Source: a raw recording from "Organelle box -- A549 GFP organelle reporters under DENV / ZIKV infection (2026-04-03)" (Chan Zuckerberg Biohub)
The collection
Live A549 human lung adenocarcinoma cells, each well carrying one GFP-tagged organelle marker, were imaged in 3D every 6 h on a spinning-disk confocal in two uninfected wells, one Dengue-virus well and one Zika-virus well, so that organelles could be compared between conditions. With this marker there are 9 Zika fields (well D3), 9 Dengue fields (C3) and 17 uninfected fields (A3, B3). Fields of one well may overlap and are not independent replicates.
This movie: one field of well D3, to which Zika virus was added; the dose is not given. Left panel: GFP-tagged PNPLA2, a marker for lipid droplets, as a maximum projection that may not span the cells' whole depth; gamma 0.7, fixed contrast, and the brightest parts can saturate. Right panel: label-free phase of the same field, one plane. 0.352 µm per pixel. Only 4 frames, at 0, 6, 12 and 18 h after the first, which was taken a few hours after virus was added. No channel reports which cells are infected. Cells can move, divide or detach unseen between frames. Bleaching, drift and focus are not corrected. The field was not chosen for what it shows and may be uneventful.

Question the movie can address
Do the PNPLA2 signal, its distribution in cells, or the cells' shape and number change over 18 h in a Zika-exposed well, and if so, how?

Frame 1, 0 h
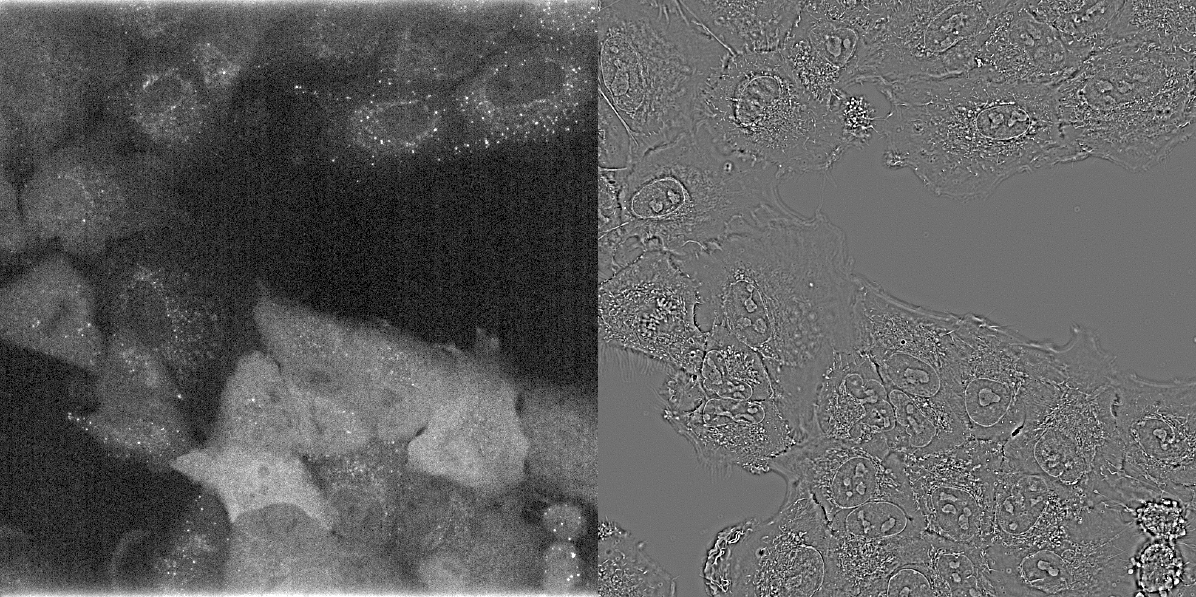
These A549 cells carry GFP on PNPLA2 (ATGL), the lipase that makes the first cut in stored triglyceride. In other work, PNPLA2 moves between a soluble or ER-associated pool and the droplet surface, where CGI-58 activates it and G0S2 restrains it; the fatty acids it frees feed mitochondria and membrane synthesis. Flaviviruses such as Zika replicate on remodelled ER, where droplets form, and can draw on or reorganise these stores. The series asks whether PNPLA2 placement and cell state shift after Zika is added, though nothing here shows which cells are infected.

A few hours after exposure, the cells form flat, spread epithelial sheets around open ground, about a fifth of the field, with broad lamellae at the free edges and mostly intact nuclei with clear nucleoli. They are also cycling: one cell beside the lower-left gap has lost its nuclear envelope and lined up condensed chromosomes in a plate, with retraction fibres left along its edge. PNPLA2 already differs strongly between neighbours. Cells along the upper gap hold it in small puncta clustered around the nucleus and scattered outward, probably on droplets. Several cells in the lower island instead fill with diffuse signal that extends over the nucleus but spares spots that look like nucleoli, suggesting a large soluble pool, probably from higher expression or few droplets to bind. Two rounded, blebbing cells of equal size touch at the lower right; they may be daughters finishing division, or dying cells. So few, this early, cannot be attributed to virus.

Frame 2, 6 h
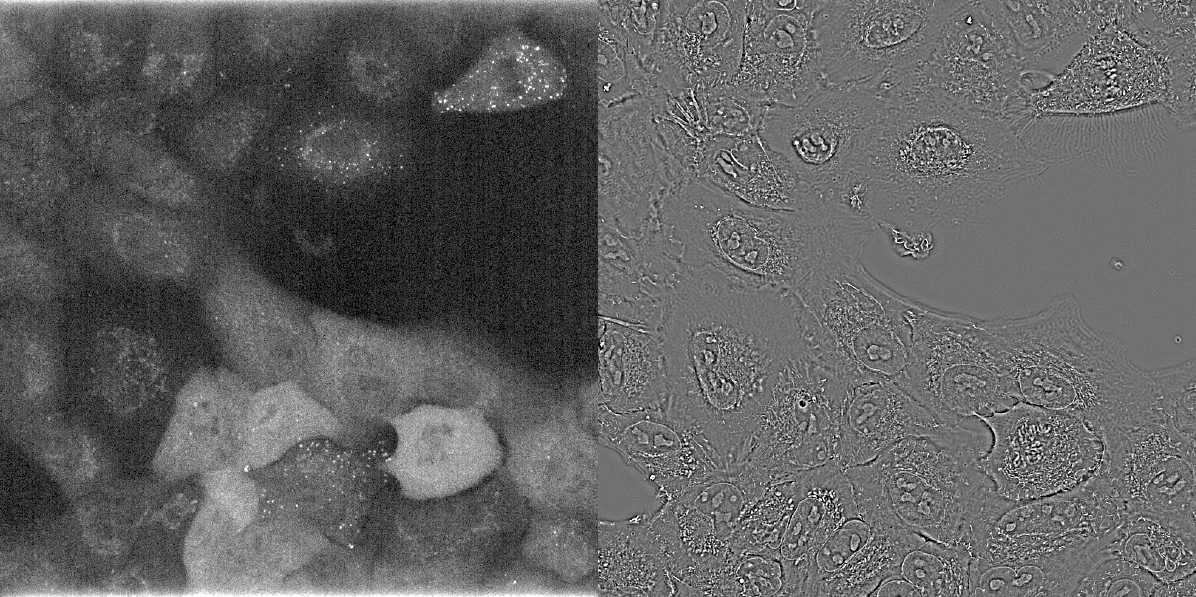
The sheet is behaving as a motile, dividing epithelium. Cells have spread into much of the open ground, cutting the uncovered area from about 20% to 11% of the field, almost closing the lower-left gap and narrowing the upper one. Two cells are caught in mitosis. The compact cell at the upper gap has its chromosomes stacked in a metaphase plate and leaves a fringe of fine retraction fibres on the substrate, as cells do when they loosen their adhesions to divide. The compact, diffuse-signal island cell has lost its nuclear envelope and holds a tangle of condensed, rod-like chromosomes, probably in prometaphase; its edges have drawn away from its neighbours. Their contraction therefore belongs to division and is no sign of injury.

PNPLA2 remains strikingly cell-specific, and the two mitotic cells show it. One keeps many bright puncta, probably droplets, scattered through the cytoplasm and absent from the chromosome plate; the other stays diffuse, with dimmer patches where the chromosomes lie. So entry into mitosis neither loads the lipase onto puncta nor strips it off in any obvious way, though contraction thickens cells and can raise projected brightness without more PNPLA2. Among interphase cells, diffuse island cells still adjoin a punctate one.

The rounded pair at lower right has gone. A flat cell with a few puncta and an irregular nucleus lies there now, so the pair may have respread or detached. No field-wide viral effect is evident.

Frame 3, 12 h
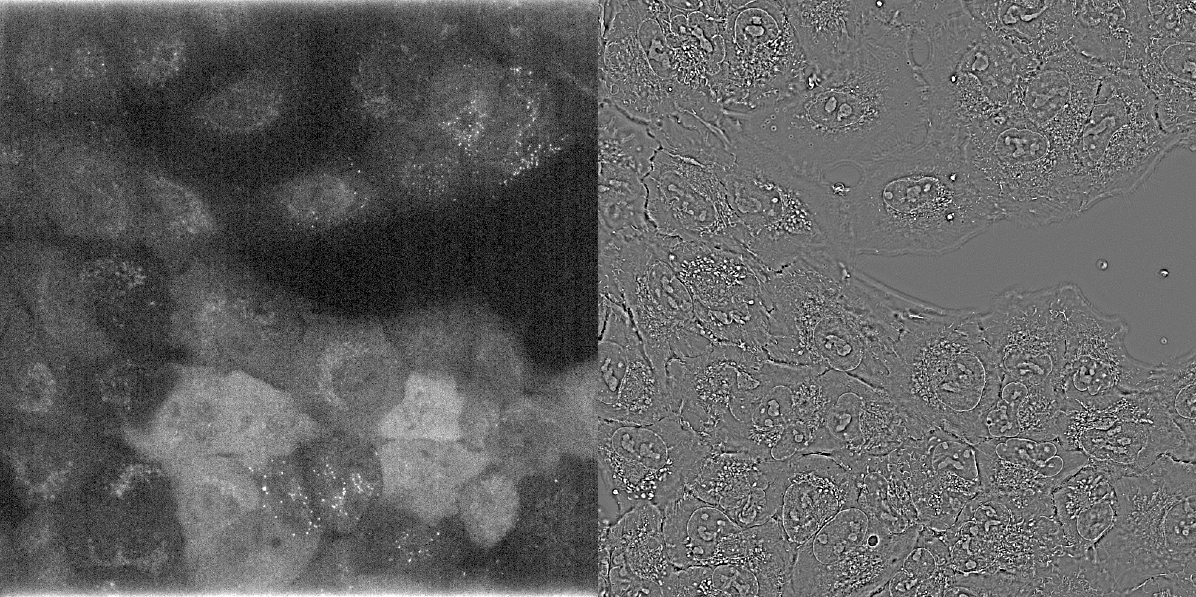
The cells are still proliferating and migrating, with no sign of a spreading cytopathic effect. The prometaphase island cell of 6 h has been replaced by two similarly bright neighbours, each with a nucleus, meeting along a straight border. They are almost certainly its daughters: together they cover a little more ground than it did and carry at least as much PNPLA2 signal, as expected if each inherited part of its large diffuse pool. At the upper gap the metaphase cell is likewise gone, and flat cells there carry two clusters of PNPLA2 puncta, consistent with division sharing out its droplets. Anaphase and cytokinesis fell between frames, so both lineages are inferred.

The lower-left gap has all but closed, and broad lamellae have advanced into the upper one, leaving about 7% of the field uncovered. The island is more crowded, its nuclei mostly intact.

PNPLA2 remains mosaic: diffuse cells still adjoin punctate ones. One large cell at the island's gap-facing side shows a grainy perinuclear crescent of PNPLA2 lying over a granular, organelle-rich zone beside its nucleus, perhaps ER or small droplets. To the left of the island, a flat cell has coarse refractile granules packed beside its nucleus with PNPLA2 puncta clustered among them, probably lipid droplets. Single cells with uncertain identity cannot establish relocalisation, let alone infection.

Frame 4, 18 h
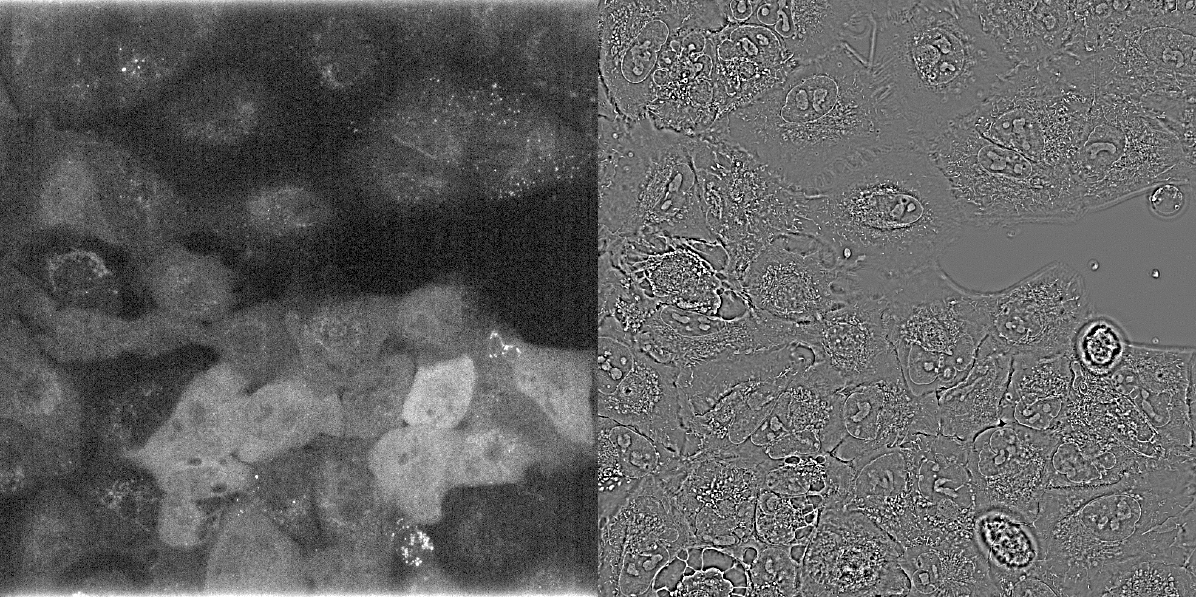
Several cells are now contracting or pulling apart, although most of the sheet stays spread, with intact nuclei, and the upper gap has shrunk further, to about 5% of the field. A round, granular cell about 13 µm across sits at the gap margin and an oval one, roughly 22 by 13 µm, in the lower island. Neither shows condensed chromosomes, and both cover at most a quarter of the area of the prometaphase cell at 6 h, so shrinkage or detachment looks likelier than mitosis, though rounded cells lie partly out of focus. Two others, beside the island and below it, have drawn in to granular cores surrounded by clear pockets crossed by thin tethers. Smaller clear pockets have opened in or between two diffuse island cells.

Pockets beside the first retracted cell are as dark in PNPLA2 as bare ground, so they are probably clefts between cells; the smaller, rounder ones could be vacuoles. In other work, Zika can induce ER-derived vacuoles and a paraptosis-like death (PMC6971992). That is one possible cause here, alongside ordinary stress, and nothing in this field reports it.

Bright PNPLA2 puncta mark both rounded cells. The retracted cell beside the island has a perinuclear cluster, but a probable match held one nearby at 12 h while spread, so retraction need not have created it. Contraction also packs droplets together in projection. The diffuse pair persists, its upper member brighter. At the upper gap, puncta have dispersed from their perinuclear clusters, while the 12 h crescent has weakened, which argues against lasting relocalisation.

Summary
PNPLA2 (ATGL) starts breakdown of stored triglyceride. In other work it moves between a soluble or ER-associated pool and droplet surfaces, and Zika replicates on ER-derived membranes that can draw on the same lipid. Here, A549 cells mostly behaved as a growing, motile epithelium. At 0 h they formed spread sheets around open ground, one cell was in mitosis, and PNPLA2 was already mosaic: punctate, probably on droplets, in some cells, and largely diffuse in several island cells. By 6 h the lower-left gap had nearly closed, and two cells were in mitosis: a punctate one in metaphase at the upper gap and a diffuse one, probably in prometaphase, in the island. By 12 h, two bright neighbours lay where the diffuse cell had been, almost certainly its daughters, and flat cells with clustered puncta occupied the other site. At 18 h about 95% of the field was covered, but two small cells had rounded up, two had retracted behind clear pockets, and smaller pockets had opened among diffuse island cells. Most nuclei stayed intact.

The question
The movie answers partly. Cell shape and coverage changed: uncovered ground fell from about 20% to 11, 7 and 5%, a closure also seen in two uninfected fields. Cell number probably rose through division, though entry from outside the field may contribute. Mean PNPLA2 signal over the cells stayed within about 5%. Bright puncta fell by count from 173 to 95, but one uninfected field fell similarly (134 to 57) and another did not (138 to 147), and focus is uncorrected, so this is no Zika signature. The mixture of diffuse and punctate cells persisted.

The late change is in cell state. Strongly refractile granules and cell edges rose to 105 counted features at 18 h, against 84 and 102 in two other fields of this well and 120 in one Dengue field, but 15 and 19 in two uninfected fields. Early counts overlapped (13 to 62). This could be early injury from virus, but with one Zika well, few fields and no infection marker it is only suggestive, and it cannot be tied to any cell here.

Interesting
1. Diffuse PNPLA2 may be a heritable cell state. A diffuse mitotic cell at 6 h gave way to two bright neighbours at 12 h, still present at 18 h, whose summed signal at least matched its own. Confidence is fairly high for the lineage, moderate for heritability, since only one family was seen and the final split was missed. Imaging every 10 minutes with lineage tracking, then measuring GFP level and droplet load in sisters, would test it.

2. Diffuse signal covers nuclei but spares nucleolus-like spots, suggesting that some GFP enters the nucleoplasm. This could be tagged lipase or a cleaved GFP fragment; cytoplasm projected above the nucleus could explain the coverage, but less easily the nucleolar gaps. Confidence is low to moderate. Single z-planes, with a nuclear stain and a GFP blot, would help.

3. Compact cells are of two kinds. Those at 6 h were mitotic, one punctate and one diffuse, so mitotic contraction alone does not produce puncta. Those rounded at 18 h were smaller, showed no chromosomes and held bright clusters, so they may be dying or detaching with droplets packed together, or stress may recruit the lipase. Confidence is low because examples are few. A neutral-lipid dye, volumetric measurement and death and viral-antigen markers, across more uninfected wells, would separate these explanations.

